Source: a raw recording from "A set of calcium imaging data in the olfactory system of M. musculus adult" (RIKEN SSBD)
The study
In vivo two-photon GCaMP imaging of the adult mouse olfactory system (sensory neurons, their axon terminals, mitral/tufted cells), made to compare activity during different nasal airflow patterns and during odors at several dilutions. This is one recording of many, not chosen for what it shows, and may be uneventful.

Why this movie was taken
It is the continuous-airflow trial with valeraldehyde 1:1000 (odor, dilution and airflow inferred from file labels); a matching trial used periodic artificial sniffs. The odor itself may be pulsed. Signal is from olfactory bulb mitral/tufted cells, inferred to be dendrites in glomeruli; GCaMP variant not recorded. Both panels show the same 509 x 24 µm strip, 0.66 µm per pixel. Top: fluorescence (gray, fixed contrast, lightly smoothed). Bottom: dF/F against the mean of 41-46 s, blurred 4 µm: black no change, red +30%, yellow +80%, white +150% or more, blue -25%, cyan -50%. 188 frames, 0.106 s apart, each the mean of 3 scans, cover 41.0-60.8 s of 315 s. Stimulus times were not recorded; the first of six presentations is put at about 48 s, an estimate from sampled trials of the series. No motion or bleaching correction; detector offset not subtracted.

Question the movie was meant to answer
Does mitral/tufted fluorescence change around the estimated odor onset under continuous airflow, and if so where, when and in which direction?

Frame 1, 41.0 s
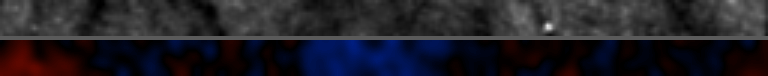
The strip crosses the input layer of the olfactory bulb, where mitral and tufted cells spread their apical dendrites into glomeruli. Each glomerulus collects axons from sensory neurons expressing one odorant receptor. Those axons release glutamate onto the dendritic tufts, while periglomerular and short-axon cells inhibit both partners and neighbouring glomeruli. GCaMP reports calcium entering the dendrites through voltage-gated channels and glutamate receptors, so it follows excitation and reveals inhibition only when there is ongoing activity to suppress. Valeraldehyde should engage a subset of glomeruli; continuous airflow removes the sniff-like pulses that normally pace the input, although airflow itself drives sensory axons in about half of glomeruli in other recordings (PMC13116878).

Before the estimated odor onset, the dendrites are already active unevenly. Diffuse neuropil-like fluorescence is broken by darker gaps, probably glomerular borders or vessels. A stretch about 85 µm wide, roughly one glomerulus, sits about 8% below its own 41–46 s mean, while another at one end of the strip is about 8% above; the unsubtracted detector offset makes such percentages underestimates. Spontaneous, local fluctuation is likely, though one frame cannot separate it from tissue movement. The small bright spot may be a cell body or bright process.

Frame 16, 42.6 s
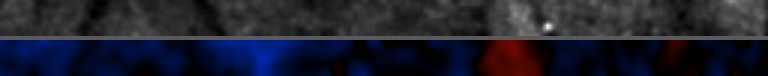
The mitral and tufted dendrites keep fluctuating in glomerulus-sized patches that rise and fall partly independently, well before the estimated odor onset. The stretch that began about 8% low is back near its mean by about 41.7 s, while the initially high end falls to about 6% below its own. A domain about 40 µm wide beside the bright spot goes from roughly 6% below its mean to 10% above it within 0.2 s, as tissue across the strip, just beyond one of the dark gaps, dips by 10–12%.

Several changes stop at the dark gaps, which suggests that dendrites within one glomerulus share a calcium signal. In other bulb recordings, common sensory input, gap junctions and glutamate spillover synchronise such sister cells. Airflow-driven or spontaneous input could be the source here. The dips may be lapses in excitation rather than inhibition. The gaps and the bright spot stay in place, so sideways movement is negligible; small focus shifts remain possible, and the newest rise still has to prove lasting.

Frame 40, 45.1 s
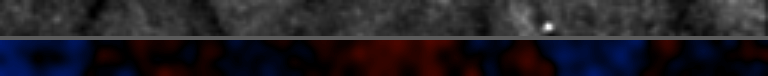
The mitral and tufted dendrites keep switching up and down glomerulus by glomerulus, with no sustained change before the estimated odor onset. The rise beside the bright spot did not last. It was gone by 43.0 s, dipped about 6% below its mean at 43.2 s, then returned to about +9% at 44.7–44.8 s and was fading by 45.1 s. The clearest unit lies between two dark gaps, about 65–80 µm apart: its dendrites go together from about 6% below their mean at 43.0 s to roughly +10% at 43.5 s, then back near it by 43.9 s. The tissue just past the bright spot and the end domain also swing from above to below their means, at different times.

This staggering favours separate, glomerulus-specific bursts, probably driven by spontaneous or airflow-evoked receptor input, over one bulb-wide rhythm. Falls taking 0.3–0.4 s are within reach of a fast GCaMP, and most domains are only weakly correlated with one another, so common tissue pulsation is at most a minor contributor. An odor response must outlast or exceed these ±5–10% swings.

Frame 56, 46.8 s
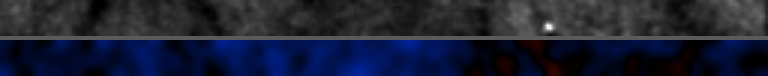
The mitral and tufted dendrites move toward a quieter state across about two thirds of the strip, still before the estimated odor onset. The central stretch, up to +6% at 45.1 s, falls to about −8% by 45.4 s. It recovers partly at 45.6–45.9 s, but then drifts down to roughly −9% at 46.8 s. Brief rises interrupt this: the end domain farthest from the bright spot reaches about +6–9% at 46.0 s, and the unit between the dark gaps about +6% at 46.4 s. Both are below their means by 46.8 s, while tissue around the bright spot stays near its mean.

The central dip probably reflects a lapse in spontaneous or airflow-driven excitation; inhibition, focus drift or slight bleaching could also contribute. The dip at 45.4 s crosses the gaps, spares the tissue past the bright spot and is partly reversed within 0.1 s. Input shared by several glomeruli, or a slight focus shift over part of the strip, must therefore act alongside separate glomerular bursts.

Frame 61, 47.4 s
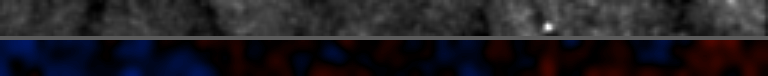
The central mitral and tufted dendrites drop further and then regain their calcium signal, ending the lapse that had deepened since about 46 s. From 46.9 to 47.1 s the low signal concentrates in a stretch about 110 µm wide, one large glomerulus or two neighbours, at 10–15% below its mean, the deepest dip so far. It stops sharply at the dark gap on the bright-spot side. By 47.2 s most of the deficit is gone, and by 47.4 s the stretch is at or slightly above its mean. This quick return argues against bleaching or lasting focus drift, and the sharp edge makes whole-tissue pulsation a less likely sole cause. Excitatory input probably resumed, though release from local inhibition would look similar.

Dendrites at the end nearer the bright spot rise only to about +4–5% at 47.4 s, while those toward the far end stay slightly low. Both lie within the spontaneous range, so neither marks an odor response.

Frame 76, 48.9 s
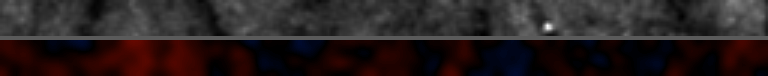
The mitral and tufted dendrites pass the estimated odor onset without a lasting calcium rise. They keep swinging within the spontaneous ±5–10% range. Much of the strip dips by about 5% at 47.6 s; the unit between the two dark gaps rises to about +7% at 48.0 s, the far end stays about 5% low until 48.4 s, and by 48.9 s the far third is up by roughly 3–9%. These changes are out of step between domains, so shared pulsation or focus movement explains little of them; spontaneous or airflow-driven receptor input is more likely.

The dendrites just past the bright spot behave locally too. A patch about 60 µm wide, ending beside the spot, is raised by about 5% from 47.9 to 48.2 s, returns near its mean at 48.3–48.5 s, rises again to about +6% at 48.6–48.8 s and is back near its mean at 48.9 s. These are probably two brief glomerular bursts. Odor may have arrived late or not yet.

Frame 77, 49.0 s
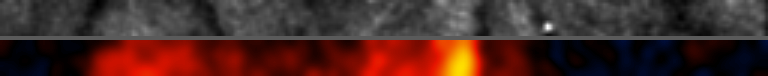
The mitral and tufted dendrites of selected glomeruli switch on strongly in a single 0.1 s step, the first change here to exceed the spontaneous range. The strongest rise, about +60% and nearly +80% at its core, is in a stretch about 20 µm wide that ends abruptly at the dark gap on the bright-spot side of the central tissue. Its neighbours over the next 50 µm reach about +24%, as do the dendrites between the two dark gaps, already about +8% at 48.9 s. The tissue on either side of these, across the inner gap and beside the bright spot, reaches about +10%. The far end falls back to its mean, and tissue beyond the bright spot stays at its own.

This selectivity suits an odor response: sensory axons expressing valeraldehyde-sensitive receptors probably release glutamate together, depolarising the tufts and letting calcium in. The stationary bright spot and silent neighbours make a focus shift unlikely. Odor arriving about 1 s after the estimated onset is plausible, but persistence is untested. The flat flanks do not show lateral inhibition.

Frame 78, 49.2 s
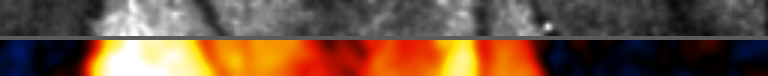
The odor-like response recruits most of the central strip within 0.2 s, and the strongest glomerulus changes. Dendrites between the two dark gaps, only about +24% at 49.0 s, now reach roughly +110–150% across about 75 µm and overtake the narrow early stretch, which rises further to around +94%. Their neighbours across the inner gap reach about +60%, and those between the central gap and the bright spot rise from about +10% to +45%. Dendrites beyond the bright spot and at the far end stay near or slightly below their means.

Growth over successive frames, in brightness as well as dF/F, more than ten times the spontaneous swings and with sharp borders, strengthens the case for odor-driven receptor input. The staggered rise probably reflects different receptor sensitivities or intraglomerular amplification. Intermediate rises could be weaker glomeruli or out-of-focus light from strong ones. The flat flanks more likely lack matching receptors than show inhibition.

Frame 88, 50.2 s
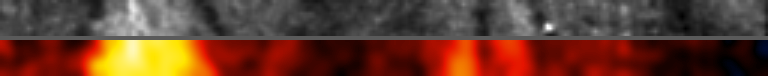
The odor-like response peaks and persists for about a second in the same mitral and tufted dendrites, which answers the earlier doubt about persistence. By 49.4 s the unit between the two dark gaps is at least +150% almost throughout, its neighbour across the inner gap reaches about +85%, and the tissue beside the bright spot about +90%. Sustained receptor input probably keeps these tufts depolarised.

The response then dips at 49.7 s, rebounds at 49.9–50.0 s and falls again at 50.2 s, leaving the strongest unit near +85% and its neighbour about +16%. Such falls are within reach of a fast indicator; GCaMP6f halves in about 140 ms in one mouse line (PMC4177405). The dip takes over two thirds of the signal across the inner gap and half in the strongest unit, while the narrow early stretch is already back to +93%. Unequal, differently timed dips and a still bright spot favour waxing and waning input or feedback inhibition over a focus shift. The outermost part of the far end is 5–13% low during both peaks and at its mean in the dip between them, which suits weak lateral inhibition; in the matching artificial-sniff trial it averages about 17% below its mean during the response. By 50.2 s the far end and the tissue past the bright spot reach about +15%, above any earlier swing there.

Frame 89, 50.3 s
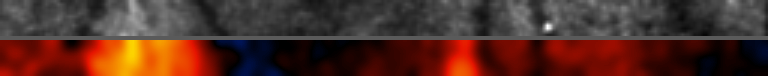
The odor-like response continues to wane, with several weakly driven dendrites at or near baseline while the strongest remain active. The unit between the two dark gaps slips from about +85% to roughly +50%, highest in its core. Its neighbour across the inner gap drops from about +16% to just below its mean, and the tissue between the central gap and the bright spot falls from about +27% to +11%. The narrow stretch that responded first holds near +30%. Outside the responders, the far end and the tissue past the bright spot stay about 15% above their means.

Receptor input is probably declining as odor leaves or sensory neurons adapt. Feedback inhibition of the sensory terminals by periglomerular cells could hasten this. The pace of the fall is compatible with a fast GCaMP and does not by itself require motion. The rise in the flanks may be release from lateral inhibition or a delayed response of their own; a small focus shift is less likely because tissue farther beyond the bright spot barely changes. The slight undershoot across the inner gap is within the spontaneous range and does not show inhibition.

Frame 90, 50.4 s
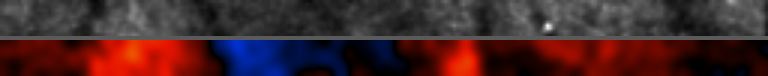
The mitral and tufted dendrites across the inner gap from the strongest unit, which had risen to about +85% at the peak, now fall clearly below their pre-odor level while the best-driven tufts stay active. The deficit deepens from about −2% to roughly −12% over some 50 µm, with a core near −15% and only a slight dip beyond. The strongest unit fades to about +30%, and the narrow early stretch holds near the same level.

The undershoot probably combines fading receptor input with either inhibition that outlasts it or adaptation that leaves sensory neurons firing less than before: periglomerular and short-axon cells recruited by the response could silence ongoing activity in these dendrites, and the active neighbour could contribute. However, its depth only matches the largest spontaneous dips. The tissue past the bright spot remains about 14% above its mean and the far end about 9%, so the drop is not part of a strip-wide dimming; lasting suppression needs a deficit longer than one swing.

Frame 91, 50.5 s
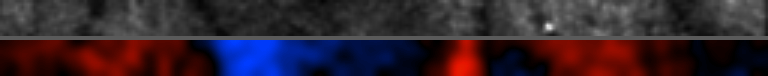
The odor-like response has nearly ended in the best-driven glomerulus, while the suppression next to it deepens and spreads. Dendrites between the two dark gaps fall from about +30% to roughly +10%, back within the spontaneous range. Across the inner gap, the deficit reaches about −20% over some 45 µm and continues as a weaker dip of about −5% through most of the central tissue. The narrow early stretch holds near +20%, so it now outlasts the stronger unit.

Receptor input is probably fading at different rates in each glomerulus. The deficit has grown over three frames and is now twice the deepest earlier dip in this domain, which favours a real suppression following the odor: inhibition outlasting excitation, probably through periglomerular or short-axon cells, or loss of tonic input. In other recordings, suppressed mitral and tufted calcium was nearly always accompanied by reduced glutamate input (PMC8059884), so lost input deserves equal weight. Tissue past the bright spot stays near +14%, opposite in sign, which a uniform dimming could not produce.

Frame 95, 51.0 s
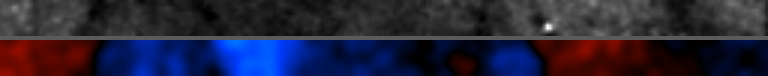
Most glomeruli that responded to odor now fall below their pre-odor calcium level, while the non-responders do not. The strongest unit, between the two dark gaps, reaches its mean by 50.6 s and sinks to about −11%. The narrow early stretch fades steadily from +20% to its mean without going below it. The dendrites between the central gap and the bright spot settle around −10%, and the deficit across the inner gap deepens to about −26%. The far end and the tissue past the bright spot stay about +10–12%, with sharp borders.

The deficit across the inner gap has now exceeded −20% for about half a second without reversing, so a single pulse-driven focus shift is unlikely. It also persists after the strongest unit falls silent, so that neighbour's ongoing activity cannot be sustaining it. Because the undershoot follows most of the responders, within-glomerulus feedback inhibition, post-spike hyperpolarisation or adapted sensory neurons losing tonic firing are all plausible. The raised flanks oppose uniform drift and could be disinhibited neighbours.

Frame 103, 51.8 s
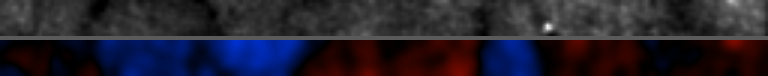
The odor-driven dendrites now recover glomerulus by glomerulus, with suppression persisting in some after others return to baseline. Across the inner gap, the deficit over about 60 µm stays near −22 to −25% until 51.5 s, then eases to about −14%. The formerly strongest unit moves from about −13% to −8%, and a 40 µm patch beside the bright spot remains about 10% low. Between them, the central dendrites climb unevenly from about −11% at 51.2 s to +4%, and the narrow early stretch reaches +9% by 51.8 s.

Deficits lasting over a second with fixed, sharp borders probably reflect glomerulus-specific inhibition or lost tonic receptor input; the same two domains also sink after odor in the matching artificial-sniff trial, which makes chance drift unlikely. Undershoot depth does not scale with response size: the strongest unit dips about half as far as its neighbour, and the narrow early stretch hardly undershoots. This weakens simple post-spike hyperpolarisation. Differences in tonic activity could contribute.

The far end peaks at about +16% at 51.1 s and falls to +4% by 51.3 s, closing a rise that began as the response waned, so release from lateral inhibition is possible.

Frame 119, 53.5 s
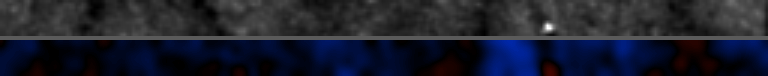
The mitral and tufted dendrites across the inner gap gradually leave their post-odor suppression, while those beside the bright spot remain low. The first group fluctuates between about −17% and −8% before coming close to its mean at 53.5 s, roughly three seconds after the deficit began. The formerly strongest unit, still 8–10% low at 52.2 s, is near its mean from 52.3 s, with small later dips to about −6%. The 40 µm patch beside the bright spot keeps its sharp edges and is still about 12% low, after easing briefly to −5% at 53.2 s. The central rise at 51.8 s vanished within 0.1–0.2 s, so it was a passing fluctuation rather than recovery.

Different recovery times in separate domains fit glomerulus-specific inhibition wearing off, or tonic input returning as sensory neurons recover from adaptation; calcium alone cannot separate these. The apparent recovery across the inner gap rests on one frame. Most of the strip is now slightly below its mean, so mild bleaching, focus drift or lower ongoing activity could add to the remaining deficits.

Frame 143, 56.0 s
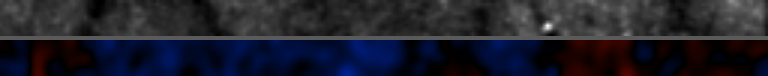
The mitral and tufted dendrites settle back into their spontaneous, patchy activity with no new odor-like response, and the last strong local suppression lifts. The patch beside the bright spot rises from about −12% to −5% by 53.9 s and is within a few percent of its mean from 54.1 to 54.3 s and again at 54.8 s, then drifts back to roughly −5 to −10%. The formerly strongest unit and the dendrites across the inner gap mostly stay 3–10% low. The recovery across the inner gap seen at 53.5 s was therefore incomplete.

Deficits this shallow no longer stand out from ordinary fluctuations, so they are weak evidence for lingering inhibition; reduced tonic input, bleaching or slight focus drift would look the same. Against this background, the central dendrites rise to about +5% at 54.8 s, ending at the gap, and the narrow early stretch to about +8% at 55.5 s. These are probably brief glomerular bursts, showing that ongoing excitation still reaches the tufts.

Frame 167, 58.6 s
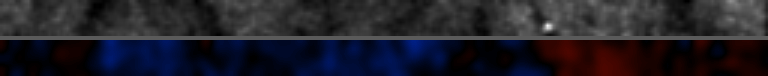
The mitral and tufted dendrites continue their patchy spontaneous activity, with no second odor-like response through 58.6 s. The glomerulus-sized domain across the inner gap, about 55 µm wide, falls to roughly −12% at 56.5–56.6 s and −14% at 57.8 s. Between these dips it stays within about 10% of its mean, and at 58.2 s it is slightly above it. The unit on the other side of the gap shares the first dip more weakly, at about −8%, but not the second, while the central dendrites stay within about 6% of their means, so bleaching or uniform tissue movement is an unlikely cause.

This domain probably has tonic excitation that can lapse or be inhibited. Its source need not be airflow: in the matching artificial-sniff trial it follows the sniffs only weakly, by about ±5%, where the patch beside the bright spot swings by about ±17%. These dips are about half as deep as the −26% post-odor deficit and far briefer, so that deficit stands out in both depth and duration. The tissue past the bright spot reaches about +9% at 56.6 s and +6% at 58.6 s, probably local bursts.

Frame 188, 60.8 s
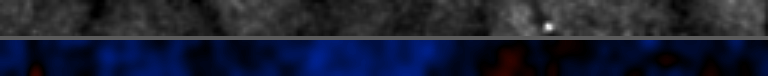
The mitral and tufted dendrites stay in their spontaneous regime to the end, with no second odor-like response. At 59.6 s the central dendrites swing from about −8% to between +6 and +10% over some 70 µm, together with those beside the bright spot, but by 60.1 s the central group is down to roughly −10%. The domain across the inner gap stays about 5% low throughout this rise, so the swing probably reflects regional spontaneous or airflow-driven input rather than whole-tissue movement, though a local focus shift could add to it.

From the far gap to the central gap, the dendrites finish about 5–10% low, while those around and beyond the bright spot end near their means. Uniform bleaching fits this contrast poorly; weaker tonic input, inhibition or tilted focus drift are possible.

Overall, the movie supports one selective, probably odor-driven calcium rise from 49.0 to about 50.5 s, reaching at least +150% between the two dark gaps. Patchy suppression followed, down to about −26% and lasting up to about three seconds, and the flanking domains rose by about 15% as the response ended. One presentation cannot show that these phases repeat, but the matching artificial-sniff trial shows the same rise and suppression in the same domains, with a similar late rise past the bright spot.

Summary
In the olfactory bulb, sensory axons sharing one receptor excite mitral and tufted dendrites within a glomerulus, while local interneurons inhibit both. GCaMP reports the resulting dendritic calcium. From 41.0 to 48.9 s these dendrites fluctuated by about ±5–10% (deepest dip about −15%) in patches, often glomerulus-sized, probably from spontaneous or airflow-driven input; the domains were largely out of step and sideways motion was negligible.

At 49.0 s a narrow stretch beside the central gap rose to about +60%. By 49.2 s the dendrites between the two dark gaps had overtaken it, reaching at least +150% by 49.3–49.4 s, and neighbouring domains followed more weakly, while the far end and the tissue beyond the bright spot showed no comparable rise. The response persisted with a rapid dip, then waned by about 50.5 s, probably as odor left or sensory neurons adapted. As it ended, the two flanking domains rose by about 15% for under a second, and several responding domains fell below baseline. Across the inner gap the deficit reached −26% and eased over about three seconds; the patch beside the bright spot recovered near 54 s. Patchy fluctuations then continued to 60.8 s without a second odor-like response.

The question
Yes, with limits. Fluorescence clearly rises in selected domains, first at 49.0 s and strongly at 49.2–49.4 s, about 1 s after the estimated onset. The 50.3 s frame still shows the two leading sites, between the dark gaps and beside the central gap. Some responders then decrease: at 51.0–51.5 s the dendrites across the inner gap are 22–27% low, and the strongest unit and the patch beside the bright spot about 8–14%, with sharp borders. Both the rise and the deficit across the inner gap exceed every earlier swing. The matching artificial-sniff trial repeats the rise in the same domains from about 49.3 s, and the suppression across the inner gap and beside the bright spot, so drift is an unlikely cause. Attribution to valeraldehyde is probable but unproven, because stimulus time was not recorded and no odor-free trial was examined. Whether the decrease is inhibition or lost tonic input remains open.

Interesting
1. Undershoot does not scale with excitation. The domain across the inner gap peaked near +89% yet sank to −26%, about twice as deep as the strongest unit. The matching trial shows the same order. This could mean glomerulus-specific inhibition or lost input; elsewhere, suppressed mitral and tufted calcium usually accompanies reduced glutamate (PMC8059884). I am confident of the pattern, unsure of its cause. Image glutamate and calcium together, average all six presentations, and block GABA receptors locally.

2. The narrow early stretch led by one frame here but not in the matching trial, so its lead is uncertain. Its slower fade is seen in both, +20% at 50.5 s here, and in the matching trial its sniff-locked peaks rise from about +12% before odor to about +40% for several seconds afterwards. It may keep receiving lingering odor or become more excitable. Confidence is moderate. Compare dilutions, and vary the delay between odor and clean-air sniffs.

3. The flanks behave oppositely to the responders. The outermost part of the far end is about 10% low at the peaks, then rises to about +15% with the tissue past the bright spot as the response ends. In the matching trial the far end, strongly sniff-driven beforehand, averages 17% low during odor, and the tissue past the bright spot reaches about +24% afterwards. Lateral inhibition followed by release is a reasonable guess; confidence is moderate for the pattern, low for the cause. Silence the responding glomeruli or track motion with a calcium-insensitive label.

